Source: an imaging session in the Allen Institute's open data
# A motor cortex neuron that sometimes fired hardest after it had been paid

For about twenty minutes, one neuron in a mouse's motor cortex controlled the animal's access to water. When the neuron fired, a drinking port slid towards the mouth. One would expect such a cell to fire more and more, and to put its largest bursts where they earn something. This one doubled its activity after a quiet first two minutes, but that only brought it back to its resting level, and there it stayed. More than half of its largest bursts in the task came after the water had arrived, when they could only postpone the next chance to drink. Those costly bursts became rare late in the session, and there are weak signs that the cell fired more often at the start of the trial.

Around it, other cells divided the trial among themselves. One grew more active as a trial dragged on, one answered the reward, and one rose just before the next trial. All of this comes from 24 hand-picked cells in one mouse on one day.

## The circuit and the task

The cells lay 125 micrometres deep in primary motor cortex, at the top of layer 2/3, in a field about 0.8 millimetres wide. Excitatory neurons in this layer receive input from sensory cortex and thalamus, excite one another, and drive the deeper cells that carry commands out of the cortex. In this five-month-old male they made the calcium indicator GCaMP6s, which glows for a second or more after a burst of spikes. Activity is given here as brightening above a cell's baseline, so 100% means twice as bright. Some of each cell's light comes from the surrounding mesh of axons and dendrites. Where it matters, I say whether a result survives removal of this shared background.

Each trial began with the port pulling back and a sound cue. Whenever the chosen cell, the conditioned neuron, was brighter than a threshold, the port stepped forward, faster for a brighter cell. Nine steps of about 0.7 millimetres within ten seconds brought water within reach. After a reward, the next trial could not start until the neuron had fallen quiet.

The mouse first rested for 3.6 minutes. It then succeeded on 10 of 11 trials in a two-minute opening block, after which the port was made less sensitive. In the main block, which lasted 16 minutes and supplies the task numbers below unless stated, it succeeded on 64 of 87 trials. The other 23 cells, which I call neighbours, had no control over the port.

Daie and colleagues (2026, preprint) have described the usual course of the first 40 trials of this task. The conditioned neuron, chosen for being active but only weakly tuned to the start of the trial, roughly doubles its activity, mostly in the second before reward. Its activity after reward grows too, lengthening the pauses between trials, while most surrounding cells change little.

## The second burst

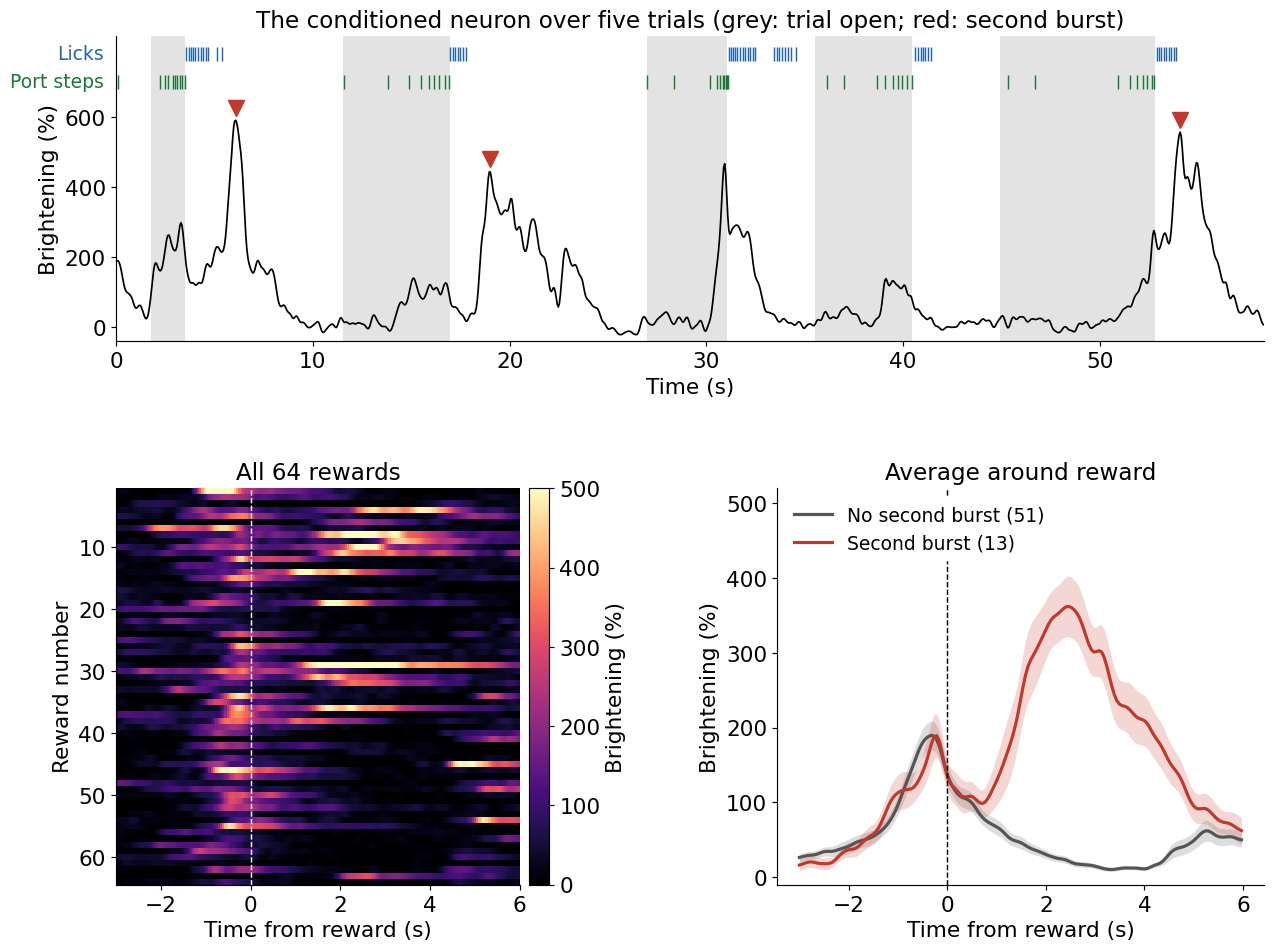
The conditioned neuron worked in bursts. It at least doubled its brightness on 59 of the 64 successful trials, and on average it peaked 0.3 seconds before the reward. Typically five of the nine steps came in the last second. The signal then fell steeply as the mouse began to lick.

After 13 of the 64 rewards the neuron fired again, peaking a median of 2.4 seconds after the water. Every one of these second bursts was larger than the burst that had just earned the reward, with a median brightening of about 470% against 220%. They included 10 of the 18 bursts in the block that exceeded 400%. Leftover calcium does not explain their size: measured from the preceding trough, they were still about twice as large as other bursts. The brain was not unusually displaced at these times either.

Reward did not make bursts more frequent. They came at about four a minute just after reward and five a minute otherwise. What differed was their size, and their cost. Because the neuron had to fall quiet first, a second burst stretched the wait for the next trial from a median of 4.1 seconds to 8.3.

Second bursts came and then went. None followed the ten rewards of the opening block. In the main block they followed 11 of the first 32 rewards and only 2 of the last 32 (p = 0.01). Their arrival fits the published average: within the day's first 40 trials, the mean wait after a reward grew from 4.2 to 6.0 seconds. It is tempting to say that the circuit then learned to avoid the penalty, but a passing change in the mouse's behaviour would look the same.

Licking offers a clue to the mechanism. Second bursts accompanied short drinking bouts, with a median of 12 licks against 16, although the link weakens once the drift of both over the session is allowed for. My guess is that the neuron belongs to some action that competes with drinking. A burst during the trial would be cut short when the port arrives and the mouse turns to lick. A burst that begins as licking falters could run its full course.

## Activity doubled early, then levelled off

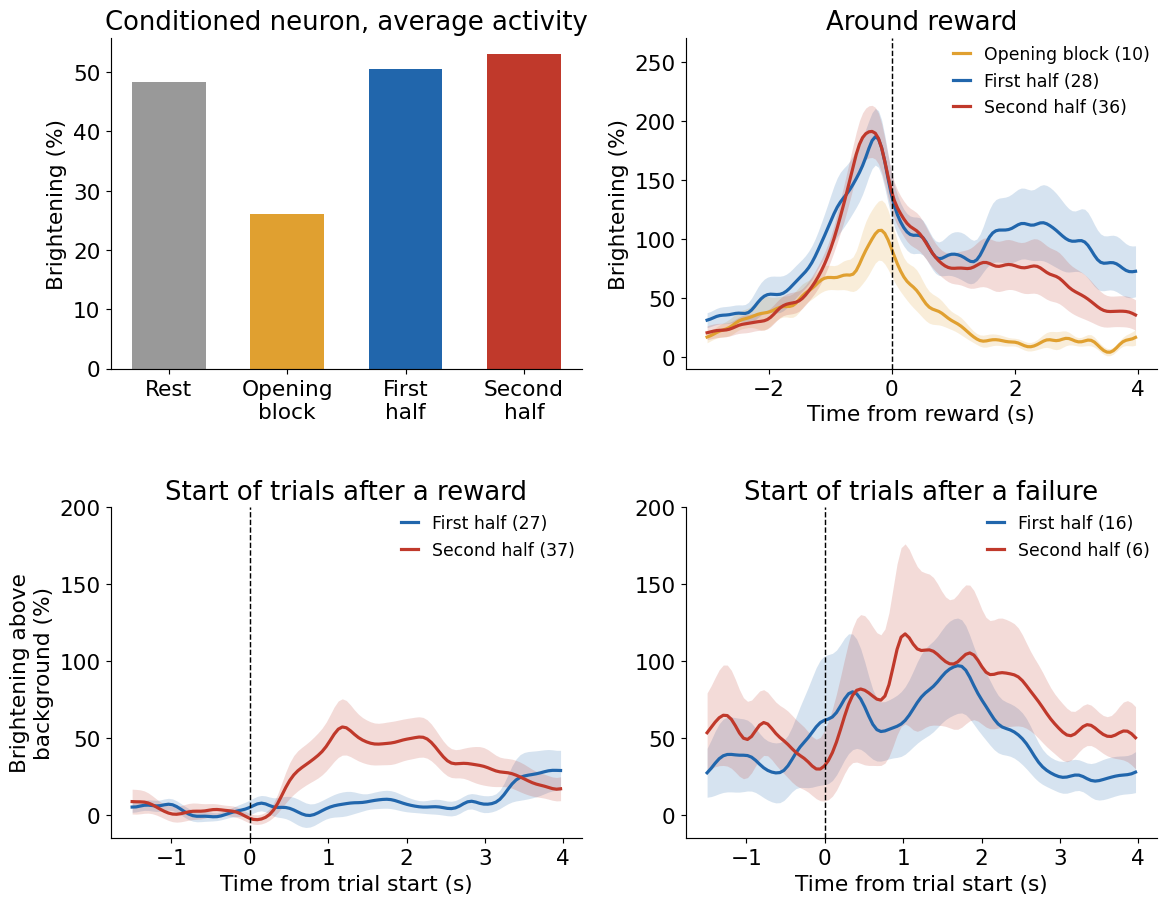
The neuron was unusually quiet in the opening block, with an average brightening of 26% against 48% at rest. In the first half of the main block its average doubled to 50%, and its brightening in the second before reward rose from 86% to 155%. That resembles the published increase, although two minutes is a short sample and a less sensitive port itself demands larger bursts before it pays.

The rise went little further, to 54% in the second half. Yet success climbed from 64% to 84% between the halves, and rewards from 3.3 to 4.8 a minute. The neuron produced 3.6 bursts a minute at rest and 5.0 in the task, a difference within chance for so short a rest. Its largest burst, about 750%, came at rest.

Part of the success was built into the task. Under the final threshold, the neuron's resting activity alone would have completed about half of all trials. The experimenter also adjusted the threshold six times, mostly downwards. With the threshold held fixed and slow changes in baseline brightness removed, the recorded activity would have won 64% of trials in the first half and 81% in the second. The improvement therefore does not vanish under a constant rule, but it is statistically uncertain (p = 0.09).

The timing of bursts may also have changed. On trials that followed a reward, the neuron brightened by only 4% at the start of the trial in the first half, and by 37% in the second (p = 0.04), the largest such gain among the 24 cells. A burst began within about a second of the start on 11 of the last 43 trials, where chance would give four. Nearly any burst during a trial won water, so what these prompt bursts bought was speed. The 18 trials that had one all succeeded, after a median of 2.2 seconds against 6.7 for the other successes.

The evidence is suggestive only. Six trials supplied about four-fifths of the late response, and in the first half prompt bursts already occurred after failed trials. With all trials pooled, the growth of the start response is not significant (p = 0.14). Nor does it explain the rise in success, which was just as large on trials without a prompt burst (58% to 77%). If the change is real, input signalling a new trial may have become better able to set off a burst the cell could already produce.

## The neighbours gave no warning of its bursts

One easy way to drive a single cell is to rouse the whole area. The neighbours show little sign of that. Their combined activity predicted only 4% of the conditioned neuron's fluctuations in held-out stretches of the recording, and their activity over the preceding second or so predicted almost none. No neighbour reliably rose ahead of its mid-trial bursts. Such independence was ordinary here: with the background removed, the other cells predicted 2% of this neuron's fluctuations and about 5% of the median cell's.

The neighbours were nonetheless engaged by the task. Most of the 23 brightened at trial start, and eight still did so with the background removed. With the same correction, four rose as the port made its final approach. During drinking seven dimmed and three brightened.

The drive to the conditioned neuron therefore probably came from a small set of partners or from outside the field, rather than from general arousal. Twenty-three cells are a thin sample, however, and close partners could easily have been missed. The bursts also coincided with shifts of the brain of under a micrometre, even when the mouse was not licking, so they may have accompanied a body movement.

## A single step of the port echoed through the field

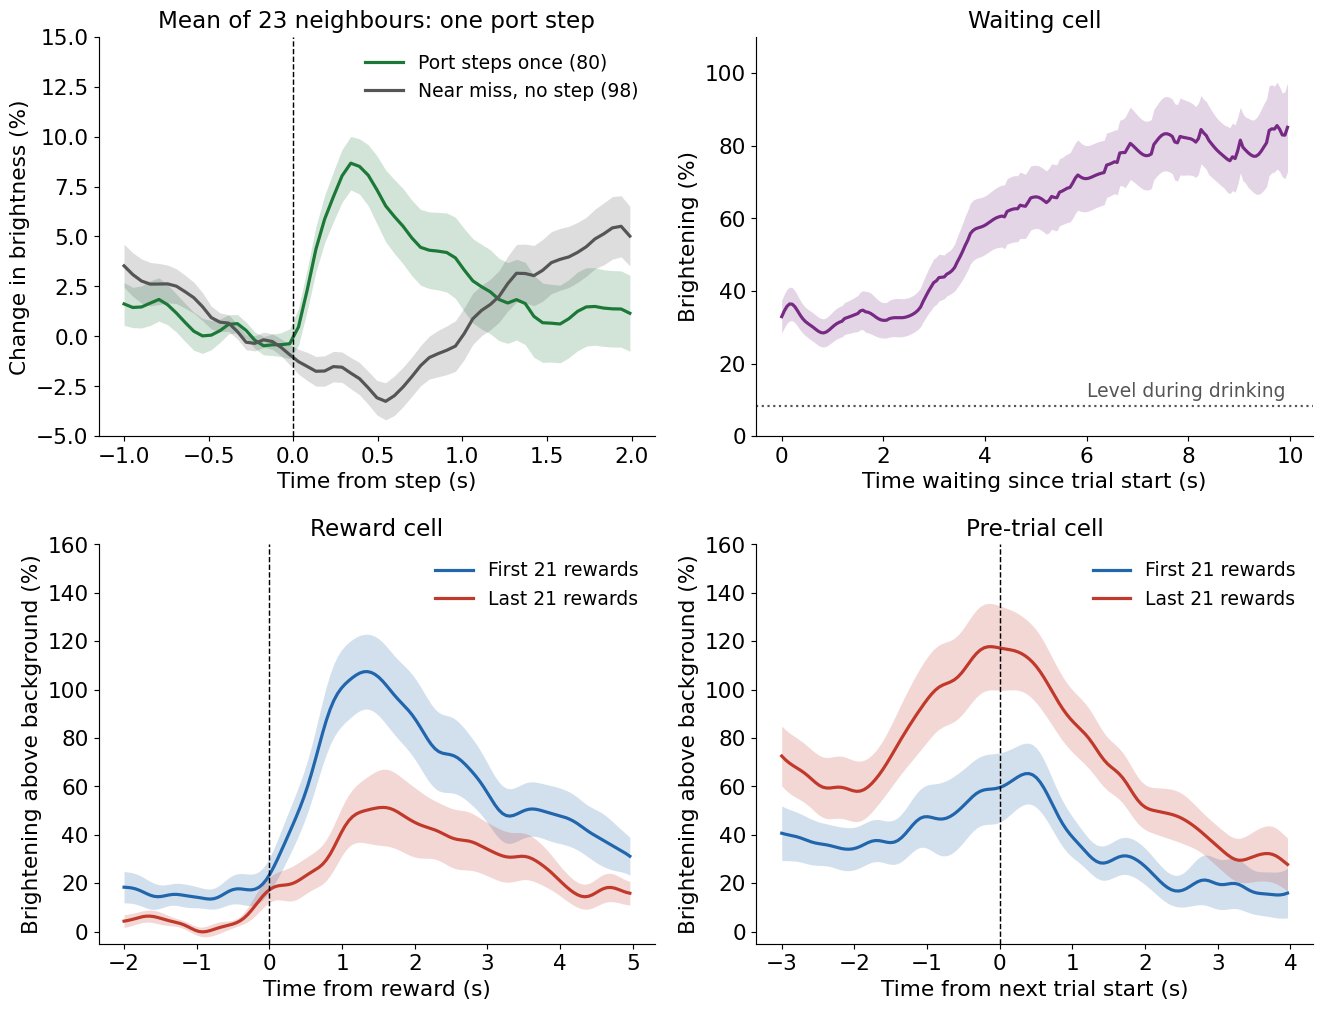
The threshold sat so close to the neuron's baseline that flicker in the light measurement sometimes crossed it. Nearly a quarter of all steps came while the cell was essentially quiet. These accidental steps make a natural experiment, because the port moved without a burst to announce it.

After 80 isolated steps of this kind, away from cues and licks, the neighbours brightened by 7% on average (upper left in the figure). The rise began within about a tenth of a second and peaked at a third of a second. It was nearly as large as their 9% response to the start of a trial, and 12 of the 23 showed it individually. When the flicker approached threshold but the port stayed still, they dimmed by 2%. Similar flickers at rest, with no trial running, were followed by an insignificant 2% rise.

The response was diffuse. Only one cell stood out once the shared background was removed, so much of it may lie in the axons and dendrites between the cell bodies. It could be sensory input, since the motor can presumably be heard and the published apparatus carries a pole that touches the whiskers. It could also reflect a small movement that the step provokes. Either way, news of a single step seems to reach this patch of cortex within a few hundred milliseconds. A circuit that has to discover which of its own events moved the port would need a signal of this kind.

## A cell that built up while nothing happened

The most unusual neighbour grew more active as a trial dragged on (upper right, which shows trials that followed a reward). On all 40 trials that lasted at least eight seconds, it rose from 42% brightening early in the trial to 78% at six to eight seconds. No other cell ramped even half as much. With drinking it fell to 8%, and it dropped on 57 of the 64 rewards. It was not counting the time since water, however. After a failed trial it fell from 88% to 47% as the next one began, with no drink in between, and on the eight long trials that followed a failure it barely ramped.

This waiting cell was also brighter when a trial was going badly. Among trials still undecided at six seconds, its brightening between the third and fifth seconds, when the gap was widest, averaged 83% on those that went on to fail and 44% on those that succeeded (p = 0.006). But the failing trials had already fallen behind, with two steps made against four. With that allowed for, the cell no longer reliably foretold the outcome (p = 0.3).

Its behaviour at rest also suggests something plainer than a timer or mounting expectation. With no trials to time, it was the most active cell of the 24, and it ran opposite to the rest of the field (correlation −0.41). Stray background light would produce the reverse sign. The shared signal rose with small displacements of the brain, a rough sign of body movement, while this cell tended to fall, though a shifting image could itself cause some of that dimming.

It may therefore be a cell that fires during stillness and is inhibited during action. Such cells are known: in whisker motor cortex, about half of layer 2/3 neurons reduce their firing when whisking starts (Sreenivasan and colleagues, 2016). On that reading, the ramp is a recovery as the mouse settles down after drinking and after the cue. The port matters too, because this was the one cell with a clear response of its own to single steps, a brief flash followed by a dip.

## A reward response faded while a pre-trial signal grew

Two other neighbours changed in opposite directions (lower panels). The first brightened after 54 of the 64 rewards, peaking 1.3 seconds after the water. Its brightening after reward halved, from 91% over the first 21 rewards to 43% over the last 21, a trend that remains significant after allowing for the number of cells examined. The mouse was not licking less. Its bouts lengthened from about 12 licks to 16, and the decline held when lick number was taken into account. So the cell did not simply follow the tongue. It also grew quieter between rewards, so the fading may not be specific to water.

Pyramidal neurons in motor cortex are known to lose their reward responses over days as a reward becomes predictable (Lee and colleagues, 2022). This cell may show a version of that within minutes, though fading thirst would look similar. Simple novelty fits poorly, because the cell barely answered the first six rewards of the opening block and then responded strongly to the next four.

The second cell began to climb nearly two seconds before the next trial, ahead of any cue, and peaked as the trial began. It did so most clearly when the trial came on its usual schedule, four seconds after reward. Its brightening in the last second before the trial doubled, from 51% to 109%. This trend is weaker evidence, since it does not survive the allowance for examining 24 cells. Drifting focus is an unlikely cause of either change, because both came mainly over the last third of the rewards, when the two cells' baseline brightness moved little.

Daie and colleagues found that learning preferentially changes the connections of neurons active before the trial, and proposed that their activity is rerouted to cells that drive the conditioned neuron. This cell has the right timing for that role. Against it, its activity on a given trial did not predict the conditioned neuron's response (correlation 0.14). It might equally mark the end of drinking or a shift of posture.

## The task changed which cells fired but kept their pairings

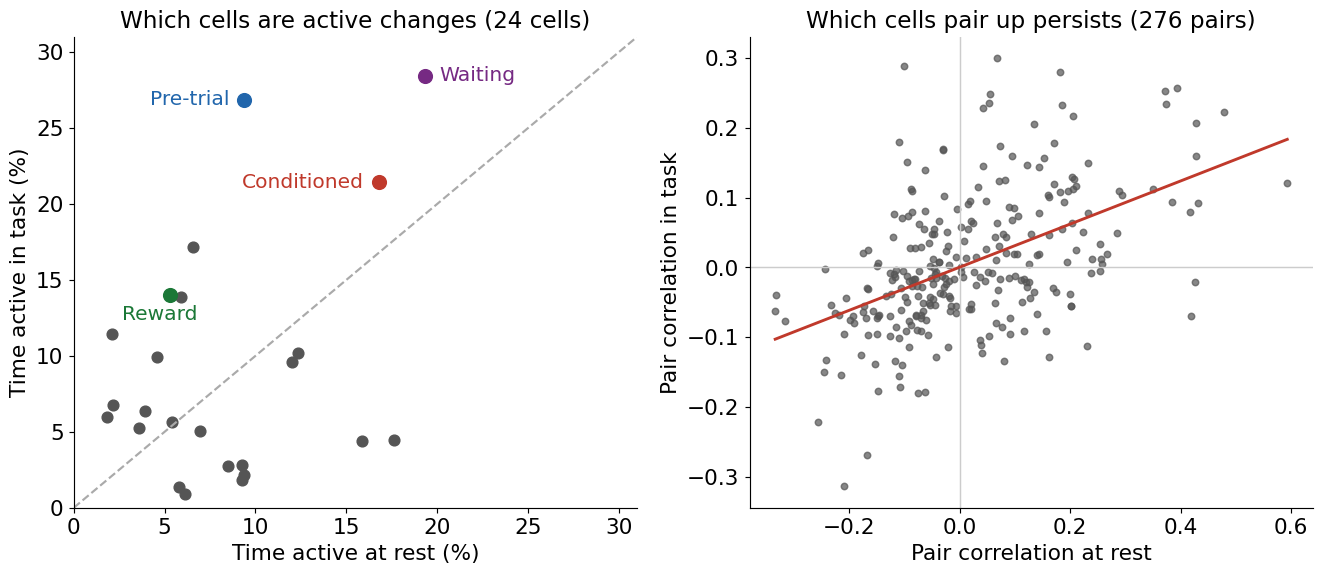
The field was about as busy at rest as in the task. The average cell was active, meaning more than 60% above background, for 8% of the time at rest and 9% in the task. But largely different cells supplied that activity. The waiting cell and the conditioned neuron were near the top in both states. Overall, though, ranking the cells by resting activity said almost nothing about their rank in the task (correlation 0.06, and no more than 0.38 with other definitions of activity). The two halves of the rest agreed at about 0.5, and a stretch of the task as short as the rest predicted the remainder at 0.7 to 0.9. Eight cells were more active at rest than in any such stretch, and seven were less active. The new order was already present in the opening block (0.7), which began half a minute after the rest ended, so slow drift does not explain it.

Resting activity also came in packets. In seven episodes, six or more cells were active together, and such moments filled 3.7% of the rest period where independent cells would give 1.1%. In the task the excess was much smaller, 1.9% against 1.5%. These packets may be spontaneous fidgets or arousals.

Despite this turnover, pairs that fluctuated together at rest tended to do so in the task. Across all 276 pairs, the two patterns correlated at 0.49 with the background removed. That is about as well as a short stretch of the task matched the remainder (0.49 to 0.55). The match persisted when responses tied to cues, steps and rewards were set aside. It fell to 0.31, still well above chance, when only large transients were counted, so residual shared light may contribute some of it.

The probable explanation is that stable connections and shared inputs determine which cells go together, while the animal's state determines which groups are called on. The conditioned neuron entered the task already able to produce bursts that would fetch water, and it never surpassed the largest of its resting bursts. If the circuit learned anything in these minutes, it was probably to call on bursts the cell already had.

